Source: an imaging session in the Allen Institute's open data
# Old habits: a motor cortex neuron earns water without firing more

A thirsty mouse has a water spout almost at its mouth. The spout is driven by a single neuron in its motor cortex, and one more burst from that cell would bring it the last millimetre and earn a drop. The mouse licks the dry metal, and several neighbouring neurons become active for seconds on end. The one cell that matters stays quiet.

This scene recurred a dozen times in the session described here. The mouse won water on two thirds of its trials, yet the chosen neuron showed no lasting sign of having been trained. It burst no more often than it had at rest, and one of the cells that heralded its bursts seems to have done so before the task began. The session shows the raw material on which learning has to work: a circuit with its own habits, some of which may get in the way.

## The circuit and the task

The cells lie in primary motor cortex, at a nominal depth of 100 micrometres, presumably near the top of layer 2/3. Excitatory neurons in this layer receive sensory and motor signals, excite one another and feed the deeper cells that send commands out of the cortex. Local inhibitory neurons hold them in check.

The mouse, a seven-month-old female, had been injected with a virus that makes neurons of any type produce a calcium indicator, so that they brighten when they fire. She also carried genes for a second indicator and for the light-gated channel ChRmine, aimed at excitatory cells. Activity is given here as a percentage above a cell's baseline brightness. A burst is a rise past 100% after at least a second of quiet.

Twenty hand-picked cells were followed through nearly four minutes of rest, when behaviour was not logged, and 18 minutes of the task. They are neighbours only in sharing a field of view, a millimetre or more across. On each trial the spout withdrew and a tone sounded. The brighter one cell, the conditioned neuron, became, the faster the spout stepped back. If it made 13 steps, about 6 mm, within ten seconds, a lick released water. The experimenter weakened the link between neuron and spout at trials 12 and 27, by a factor of 3.4 in all, and later eased it slightly. Afterwards, a laser stimulated a second, mostly different set of 20 cells for 31 minutes.

In other work with this task, mice typically learn within minutes: the conditioned neuron's activity roughly doubles by trial 40 while most neighbours change little (Daie and colleagues, 2026, bioRxiv preprint). How much practice this mouse had had is not recorded. She plainly knew the spout, collecting water a median of 75 ms after it arrived.

## The conditioned neuron earned water without firing more

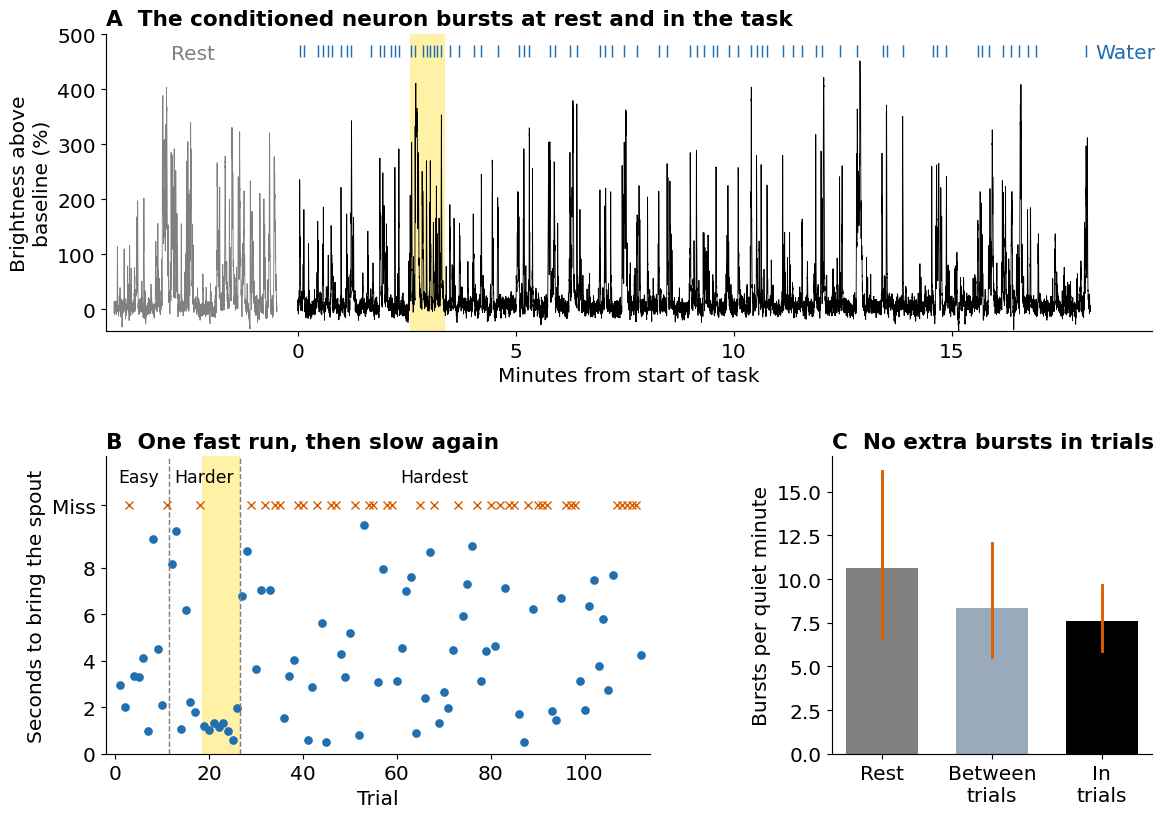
The neuron brought the spout home on 75 of 112 trials. It did so in rushes, typically making 9 of the 13 steps in the final second. But such bursts were already its habit (panel A). It was the most active of the 20 cells at rest, and may have been chosen for that. For each minute spent quiet, it started 10.6 bursts at rest, 8.3 between trials and 7.6 during trials, when they counted (panel C, with 95% intervals). Bursts peaked at about 200% at rest and 190% in the task. Mean activity was 49% at rest and 33% in the task, a difference within the cell's ordinary fluctuation, and it did not climb as the trials went on.

Had the cell simply repeated its resting activity, it would have won about 78% of trials. It actually won 67%. A good success rate was therefore no evidence of control.

Two observations point the other way. The neuron rose around the tone by an average of 17 percentage points, though this came from a minority of trials, and partly from a rule that made it fall quiet after each reward. And on trials 19 to 26 it delivered eight rewards in a row, each within two seconds (panel B, yellow). If trials were independent, so tight a cluster of early firing would turn up somewhere in the session about 4% of the time. The task was then made harder, and the run ended. The new setting alone does not explain this: under it, the activity of those eight trials would have brought the spout in a median of 1.4 seconds, whereas the next 15 trials took 7.

The run may have been the start of learning, cut off when the reward became harder to earn. It may equally have been a passing state, since the cell averaged 83% during those 48 seconds and had reached 98% over an equally long stretch of rest. Either way, the likeliest source of most rewards is input that was already making this cell burst.

## One step short, other cells are busy

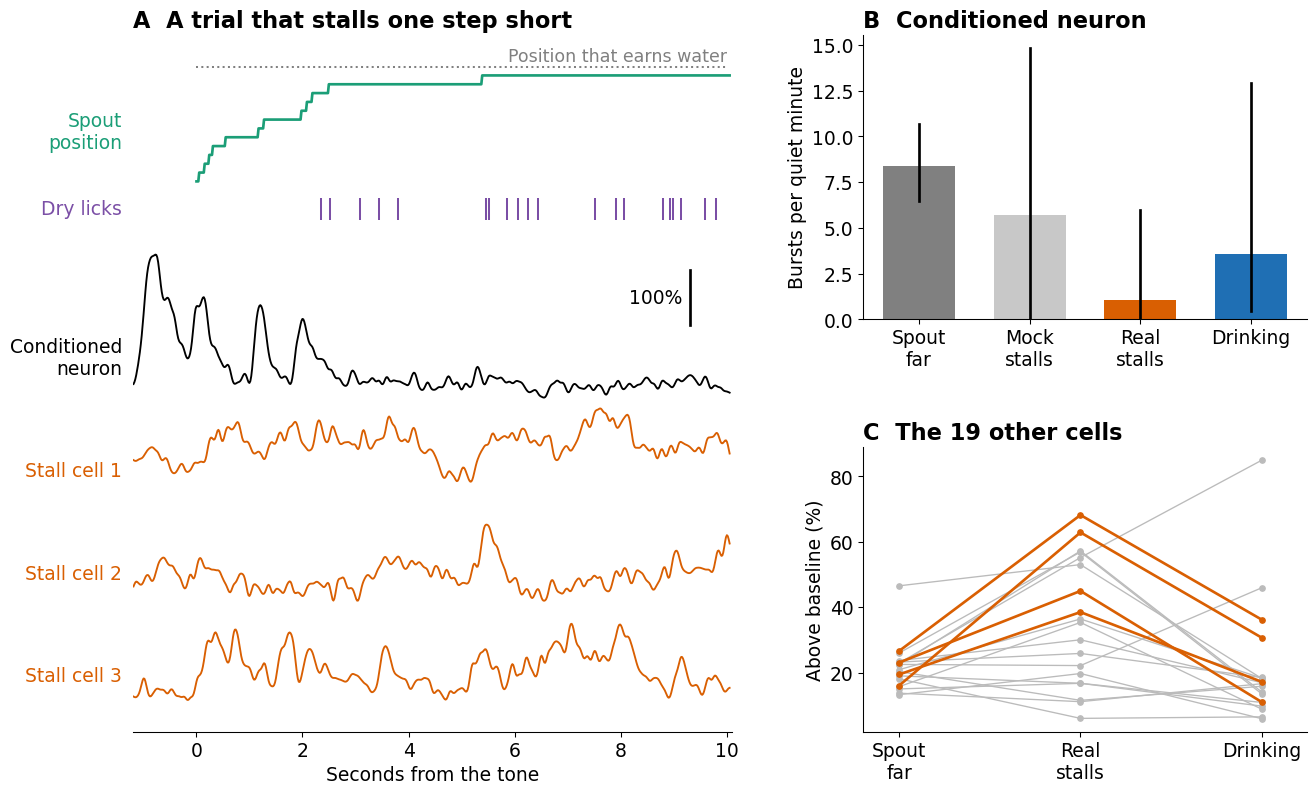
The tongue could reach the spout slightly before the spout reached the position that paid. Sometimes a burst ran out in this gap, leaving the spout stalled within about 1.2 mm of the goal (panel A). In all 12 trials with a sustained stall, the mouse licked the dry spout. In six of them small flickers of the signal eventually crept the spout home. Ten of the session's 37 failures ended only one or two steps short.

The conditioned neuron rarely burst in this situation. It started one burst in 56 quiet seconds of stalling, against 66 in 472 seconds with the spout farther off. That is 1.1 against 8.4 per minute (panel B, with 95% intervals). Part of the gap is expected, because stalls arise when the cell enters a lull. Its own activity, replayed at random times, produces mock stalls with 5.7 bursts per minute, and a rate as low as the real one about one time in twenty. The extra silence is therefore only suggestive, having been noticed after the fact in about a minute of behaviour.

The circuit around it was clearly busy. Four of the 19 other cells became reliably more active during stalls, and one less so (panel C, with the four in orange). The strongest rose from 27% with the spout far away to 68% in a stall, and fell to 36% during drinking. All four were more active when the mouse licked for nothing than when she was a second or two into drinking. The brain shifted slightly during both kinds of licking, on average by under a micrometre, and at least two of the four kept their preference for dry licking once that motion was discounted.

If the silence is real, a plausible mechanism is competition between actions. A spout within reach calls up licking, which has its own cortical cells and may displace whatever movement or state drives the conditioned neuron. Licking of any kind might do this. The neuron averaged 38% during drinking, but mostly by carrying on activity already under way: it started only two new bursts in 33 quiet seconds of drinking. Whether it was inhibited in stalls or just lacked input cannot be seen here.

## Some bursts are announced by neighbours

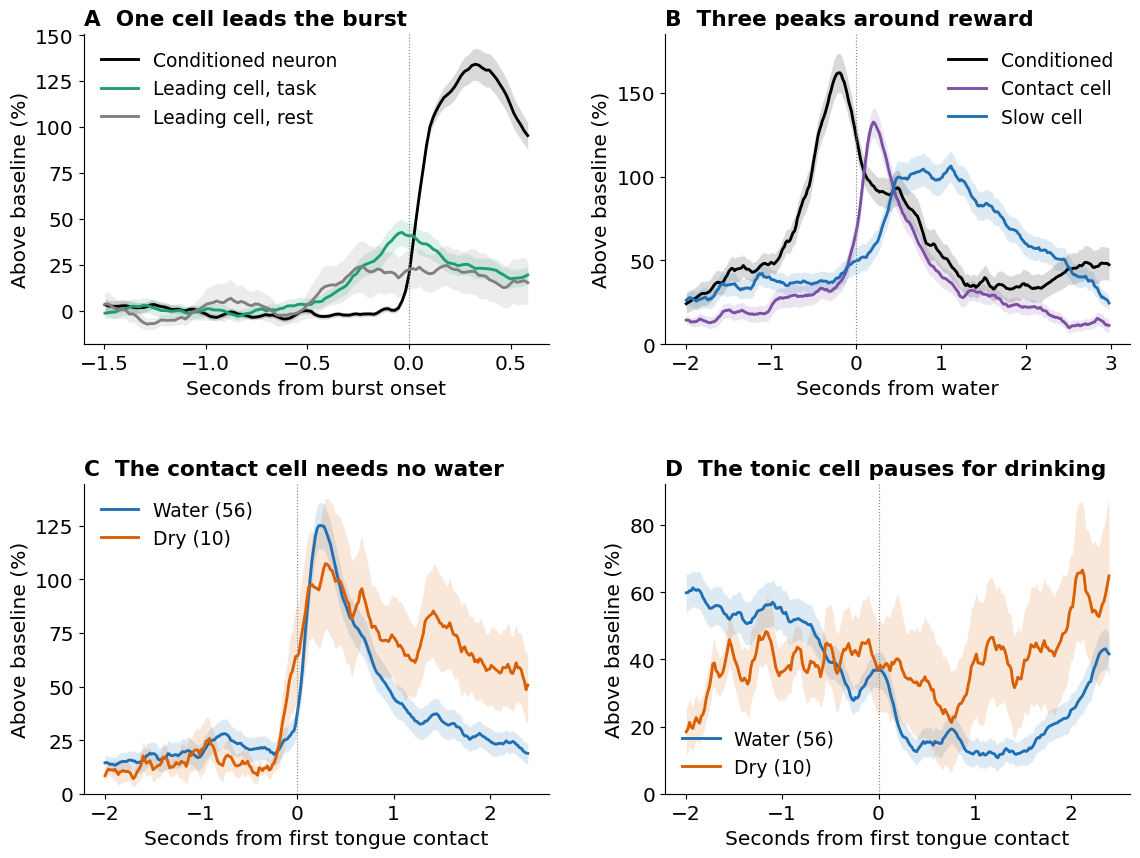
The conditioned neuron was often a latecomer to its own event. Nine of the 19 other cells brightened in the 0.3 seconds before its bursts, and about half of these still did so with brain motion discounted. The clearest, the leading cell, was halfway up a quarter of a second before the burst began (panel A). It was not simply reacting to the apparatus, because it also led on the 52 bursts with no recent tone, lick or spout step.

When the leading cell fired while the conditioned neuron was quiet, a burst followed within a second about 40% of the time. At an arbitrary quiet moment the chance was 12%. This relationship may be older than the day's task. The two cells' activity matched best at a lag of 0.38 seconds during the task and 0.4 to 0.5 seconds at rest. The correlation was weak in both, about 0.13, and at rest only a handful of bursts were clearly led.

The warning was only partial. A quarter to a third of bursts had a clear lead from this cell, and it gave no reliable lead before the 28 bursts between trials. On held-out data, the neighbours together told an imminent burst from continued quiet with a score of 0.71, where 0.5 is chance and 1 is perfect. Brain motion, sampled less than twice a second, gave no warning and grew mainly after a burst had begun.

A third of a second is far too long for one synapse. The cells may instead belong to successive phases of a body movement, perhaps a shift of posture or of a forelimb. That is a guess, as body movements were not measured here. Daie and colleagues propose that learning reroutes earlier, preparatory activity toward the conditioned neuron. Their preparatory activity comes before the trial starts, so this brief lead may be a different thing.

## Two apparent reward responses need no water

Most of the sample joined in around a success. Twelve of the 19 other cells were above their usual level in the second before water. Three responses stood out in sequence (panel B). The conditioned neuron peaked 0.19 seconds before water, as the task all but dictates. A sharply timed contact cell, one of the four stall cells, peaked 0.21 seconds after it. A slow cell then held a plateau from about 0.5 to 1.2 seconds. A finer ordering of all 20 cells did not repeat well between alternate trials.

The two later cells look like reward detectors, but the stalls show otherwise. The contact cell rose by 83 points when the tongue first met a spout that gave water, and by the same 83 points when it met a dry one (panel C). It answered 73% of 56 wet contacts and 6 of 10 dry ones. The slow cell was also about as active after dry contact as after water, 86% against 79%, though it varied greatly between dry bouts. The first probably reports touch on the tongue or the launch of a licking bout, and the second some sustained part of the mouth's activity. Expectation of water, presumably present in both cases, could also drive them.

What water mainly brought was quiet. One to two seconds into drinking, 15 of the 20 cells had dropped from their level during the approach. Nine were below their session average and only two above it. One was the slow cell. The other may truly prefer water, as it averaged 46% in drinking and 22% in stalls. One reading is that most of these cells are engaged while the tongue is searching, and fall away once lapping becomes a routine that brainstem circuits can run. Dry licking also made fewer contacts, about 4 against 10 per second at first, so the movement differed as well as the outcome.

## Two cells that seldom rest, and one that ignores the task

Most cells fired in separate episodes, and the typical one was above 30% for about a fifth of the time. Two were above that level for half the session, rising and falling continuously. One of these was the strongest stall cell.

The other, the tonic cell, ran opposite to most of the population as reward approached. It began to dim as the spout closed in, fell from 49% to 20% during drinking, and recovered as licking ended (panel D). It dipped early in dry bouts too, so the pause need not depend on water, but over whole stalls it averaged 53%. It also rose by 8 or 9 points around the tone and around isolated spout steps.

Such continuous activity is typical of inhibitory interneurons, which the virus could have labelled. If both cells are inhibitory, they would supply inhibition at different moments, and the stall cell would be a candidate for quieting the conditioned neuron. Nothing in the recording confirms their type.

At the other extreme, one cell had clear calcium events but no reliable response to the tone, the spout, stalls or drinking. It appears to be one of two cells also included in the laser test, where it responded by 140%. Its inputs presumably concern something the task never measured. To a lesser degree this was true of most cells. Task events and licks predicted less than a tenth of the moment-to-moment variation in 16 of the 20.

## A driven cell rarely recruits another in the sample

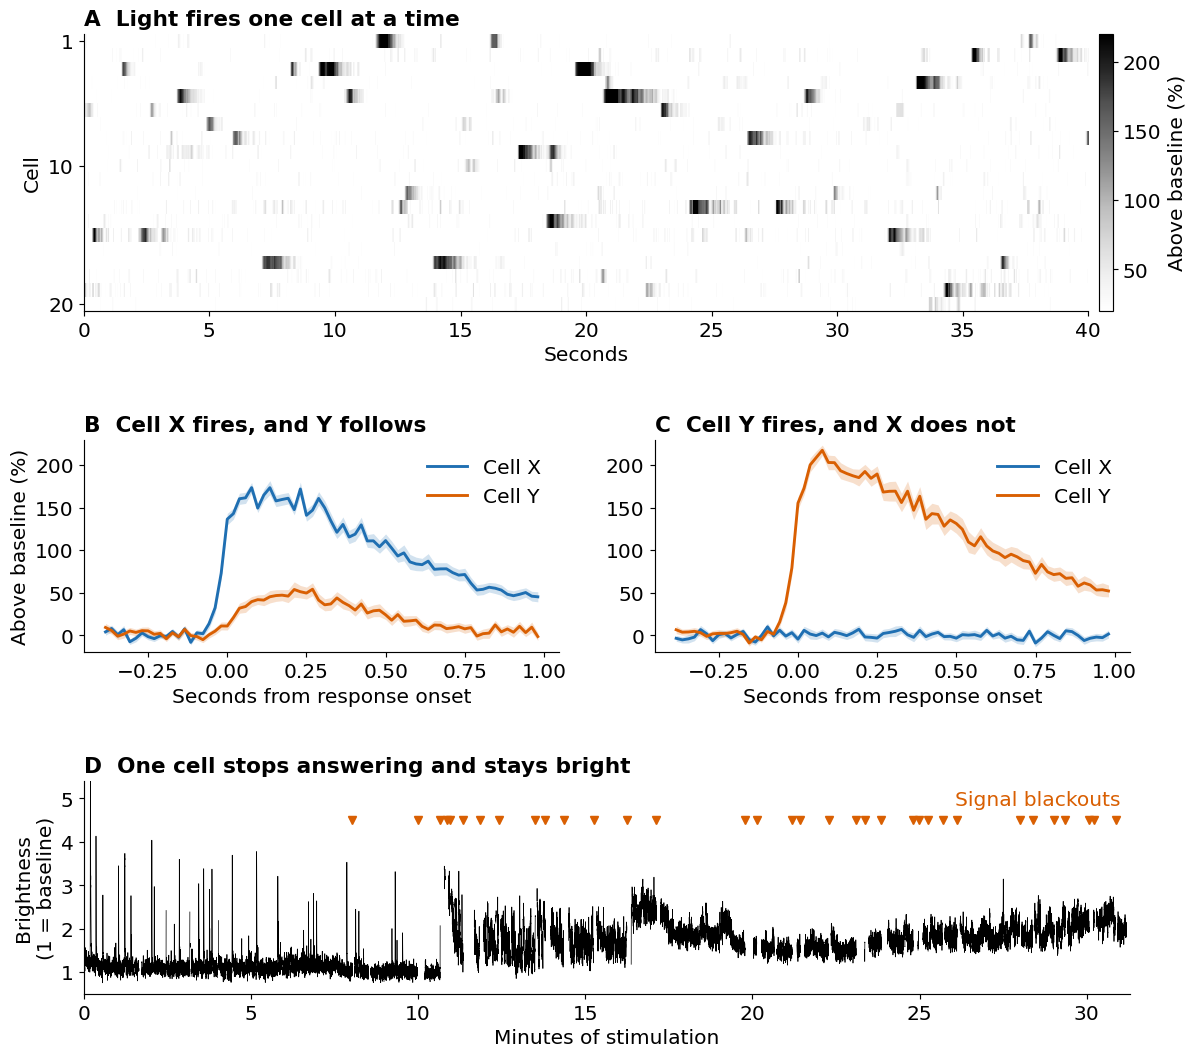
In the final block the laser fired every 1.13 seconds. Its log lists 80 patterns of four targets each, so unrecorded cells may also have been hit. Which recorded cell it aimed at each time has to be inferred from the responses, but these were very distinct (panel A). During the first eight minutes, exactly one of the 20 cells responded on 91% of stimuli. Cells firing independently at the same rates would have done that on 38%. The median response was 176%, about the size of the conditioned neuron's natural bursts.

These large events hardly spread. Of 380 possible directed pairs, only two showed a reliable effect of one cell on another, and 365 differed by less than 5 points. One of the two effects was small, about 10 points. The other was striking. When cell X fired, cell Y rose by 43% on average, responding on 41 of 72 occasions and reaching half height about 40 ms after X. When Y fired, X changed by 1% (panels B and C). Y followed 6 of X's 24 weakest responses and 19 of its 24 strongest.

Simple leakage of fluorescence between the two is unlikely, because Y often failed altogether and the effect ran only one way. An unusually strong synapse could do this. In mouse visual cortex, most connections are weak and a small minority are strong (Hage and colleagues, 2022, eLife). But light aimed at X could also have grazed Y or its dendrite, which would give the same dependence on strength. Without the cells' positions, stray light is at least as likely as a synapse.

The general lack of spread is the firmer result, although weak excitation and inhibition of already quiet cells would be invisible, and many pairs may have been too far apart to be connected. It fits the idea that a burst needs input from many cells at once, which the leading cell might mark without being its sole cause. Neither that cell nor the conditioned neuron was among those followed in this block.

## One cell was probably injured by the light

One stimulated cell changed abruptly in the eleventh minute (panel D). It had responded on 27 of the preceding 499 stimuli, its fair share among 20 cells. It responded on none of the 822 that could be observed afterwards. Its brightness jumped to nearly three times baseline and was still 1.8 times baseline in the last ten minutes, while the other cells had dimmed by about 15%.

The change coincided with a blackout of the whole recording. There were 34 of these, and 31 began within about a tenth of a second of an inferred stimulus. The second and third began while this very cell was responding, and it came out of the third in its altered state.

A likely explanation is that the laser damaged something at this spot, producing flashes that tripped the light detector and leaving the cell unable to clear its calcium. This is an inference from timing, without images to confirm it. The trouble was largely local. The remaining cells typically kept 87% of their early response to the end, though two fell below half.

## What one session can say

These are 38 or so selected cells in one mouse, and their signals include some glow from surrounding tissue, so the fractions describe this sample only. Within it, the conditioned neuron earned water without exceeding its resting burst rate, and the two clearest responses to reward also came with dry licks. The silence in stalls is less certain, but worth testing. If it holds in other animals, how easily a neuron can be trained will depend partly on whether it can fire during the things an animal does when it expects to be paid.

